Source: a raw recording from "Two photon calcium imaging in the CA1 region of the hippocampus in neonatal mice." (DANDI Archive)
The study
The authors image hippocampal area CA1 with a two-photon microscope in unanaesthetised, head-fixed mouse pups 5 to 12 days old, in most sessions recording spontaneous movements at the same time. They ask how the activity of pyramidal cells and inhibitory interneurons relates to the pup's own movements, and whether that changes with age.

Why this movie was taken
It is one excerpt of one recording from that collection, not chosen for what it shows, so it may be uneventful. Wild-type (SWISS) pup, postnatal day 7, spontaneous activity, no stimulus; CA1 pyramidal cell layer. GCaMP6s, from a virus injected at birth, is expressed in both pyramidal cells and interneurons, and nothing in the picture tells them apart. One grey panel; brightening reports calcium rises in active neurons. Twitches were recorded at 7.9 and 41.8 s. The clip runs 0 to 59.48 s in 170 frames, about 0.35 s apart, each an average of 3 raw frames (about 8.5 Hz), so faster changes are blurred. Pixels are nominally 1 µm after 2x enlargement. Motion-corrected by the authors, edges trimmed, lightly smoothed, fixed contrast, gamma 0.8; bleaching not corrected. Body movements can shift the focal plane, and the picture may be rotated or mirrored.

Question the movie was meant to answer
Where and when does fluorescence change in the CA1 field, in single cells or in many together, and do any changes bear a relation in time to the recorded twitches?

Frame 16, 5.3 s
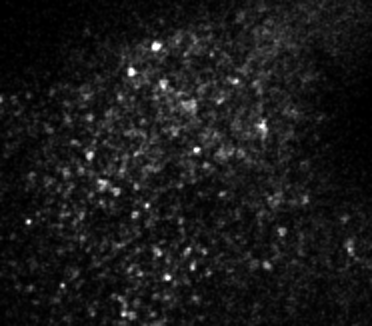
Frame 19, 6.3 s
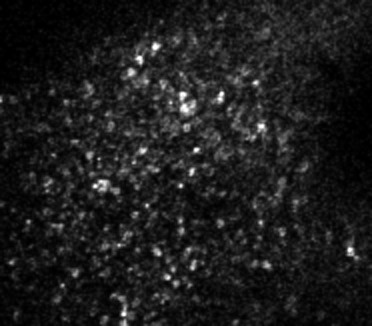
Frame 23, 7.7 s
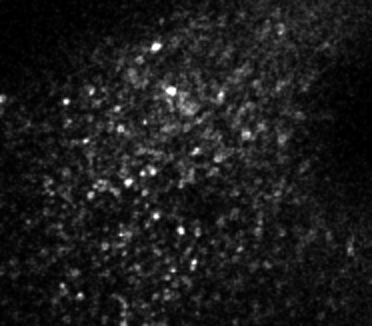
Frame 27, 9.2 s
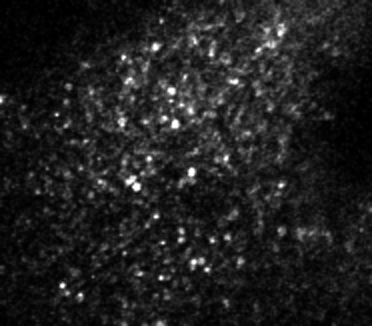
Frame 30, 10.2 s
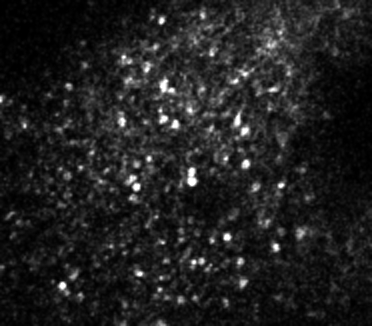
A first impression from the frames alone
Two touching neurons take turns being active across the whole clip. In the sampled frames one partner is lit at 4.9-7.7, 30.3-32.0, 35.5-37.3 and 47.5-52.4 s. The other is lit at 11.3-15.5, faintly at 20.1, at 33.8-34.5 and at 45.8-46.1 s. They are not clearly bright together in any sampled frame, and they swap between 32.0, 33.8 and 35.5 s and again between 46.1 and 47.5 s. Landmark cells such as the upper-central one return to the same place, so lateral misregistration explains the swap poorly. Inference: the partners may belong to different input groups, or one may suppress the other directly or through an interneuron. Alternatives are chance among many neighbouring pairs (I found this pair after looking), small depth changes favouring one cell or the other, or one elongated cell lit at different ends.

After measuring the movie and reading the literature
Two neighbouring neurons alternate no more than chance
Two touching brain cells in a mouse pup mostly lit up at different times for one minute, but no more so than chance allows, and in another clip of the same spot they appeared to brighten together at least once.

What the claim needs and could not get comes first: spike-level traces over the full session, a depth reference and a perturbation. None is available, so mechanism is untested. The tests that could be run do not support the claim.

Two sources are seen about 8 pixels apart, with repeated positions and their own calcium transients. The right cell has 4 onsets (4.9, 29.6, 34.8, 47.5 s) and the left 6 (11.3, 14.1, 19.4, 31.0, 33.4, 45.0 s). The first reader's times are right. "Never together" is not: in 1 of 4 right-cell events, at 34.8-35.2 s, the left is still bright. A third, larger profile also lights the right side at 10.9-13.4 s.

The timing is not beyond chance. Correlation is -0.09 (p=0.42) and overlap p=0.42. Jointly bright frames number 2 where chance gives 8, p=0.11 before allowing for selection after looking. Left-then-right succession occurs in 2 of 4, p=0.22. Among 22 active adjacent pairs this one is at the 32nd percentile.

In another clip of the same field the correlation is positive, 0.21 to 0.32 depending on the centres used. Of 8 frames with the left bright, 7 have the right bright. Only one of the two joint events, at 22.9 s, shows two separate peaks; in the other, light from the left may leak into the right. The right profile is lower and broader there, so that these are exactly the same cells is inferred.

Evidence against my reading: the low count of joint frames, and a small excess of low correlations among adjacent pairs (5 of 22 and 4 of 21, against 36 and 27 of 400 distant pairs). Crosstalk between overlapping fits may cause that excess; I did not prove it. Discarded surround-subtracted traces looked more opposed.

Processing could contribute. Three-frame averaging hides co-activity order below 0.35 s, saturation clips amplitudes, motion correction does not fix depth, and a one-minute excerpt makes chance alternation easy. Similarity of static structure is ordinary at the swaps but lower in frames 22-34, after the twitch and during strong activity, so a depth change there is possible.

Best explanation: two nearly independent neighbours, selected after looking (about 85%). Ten events fail to reject independence; they do not prove it. Low, weakly distance-dependent correlations are already reported in neonatal CA1 (PMC9762703). I found no alternating pair in the source passages read. Nothing new is established, so the score is low.

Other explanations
1) Mutual or interneuron-mediated suppression, or opposed input groups: about 3%. For: few jointly bright frames, two quick L-to-R successions, the small excess of low correlations among neighbours. Against: none of the pair's own tests exceeds chance, L is still decaying when R starts, and they are co-active in the second clip. Needed and not possible here: spikes, perturbation, full session.

2) Depth shifts favouring one cell or the other: about 7%. For: elongated profile after the twitch, different R shape in the second clip, and static-structure similarity dips to 0.75-0.82 in frames 22-34 (median 0.85), although strong population activity then confounds this. Against: at the swaps in frames 94-101 and 134-137 similarity is 0.81-0.88, within its usual range, and transients have sharp rise and slow decay. No z-stack.

3) One elongated cell lit at different ends: about 3%. Against: separate repeated centres, independent onsets.

4) Lateral misregistration: about 1%; shift at most 0.1 px.

5) A third overlapping source at 10.9-13.4 s is likely but does not produce the swaps.

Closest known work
Nearest: PMC9762703 (opened in passages). In neonatal mouse CA1 two-photon data, pairwise correlations are low (13% of pairs significant at P4, 23% at P11) and depend weakly on somatic distance. Same: neighbours in pup CA1 need not be co-active. Differs: population statistics, no alternating pair. What is left as new: nothing established.

PMC12933062 (opened in passages): adult CA1 place cells, no extra nearest-neighbour similarity. Differs: adult, place tuning.

PMC7438055 (opened in passages): DeepCINAC, overlap and false transients from neighbouring cells in pup CA1. Same: the technical hazard here.

PMC9363116 (source, opened in passages): see above.

PMC6173769 (not opened, abstract): neocortical lateral inhibition through Martinotti cells, the kind of mechanism proposed; not tested here.

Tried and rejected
Surround-subtracted traces made the pair look more opposed (r=-0.24, p=0.11) and neighbours generally negative. They were rejected because a surround containing the neighbour creates false anticorrelation, and replaced by joint source fits. A distance control with the joint fits still found a small excess of low-side pairs among neighbours: 5 of 22 and 4 of 21, against 7-9% at larger distances. I first counted two joint events in the second clip; only one has two separable peaks, so the second was downgraded. One script error in a check was redone in a check. Not possible here: full-session or spike-level traces, z-stack, cell identity, perturbation.

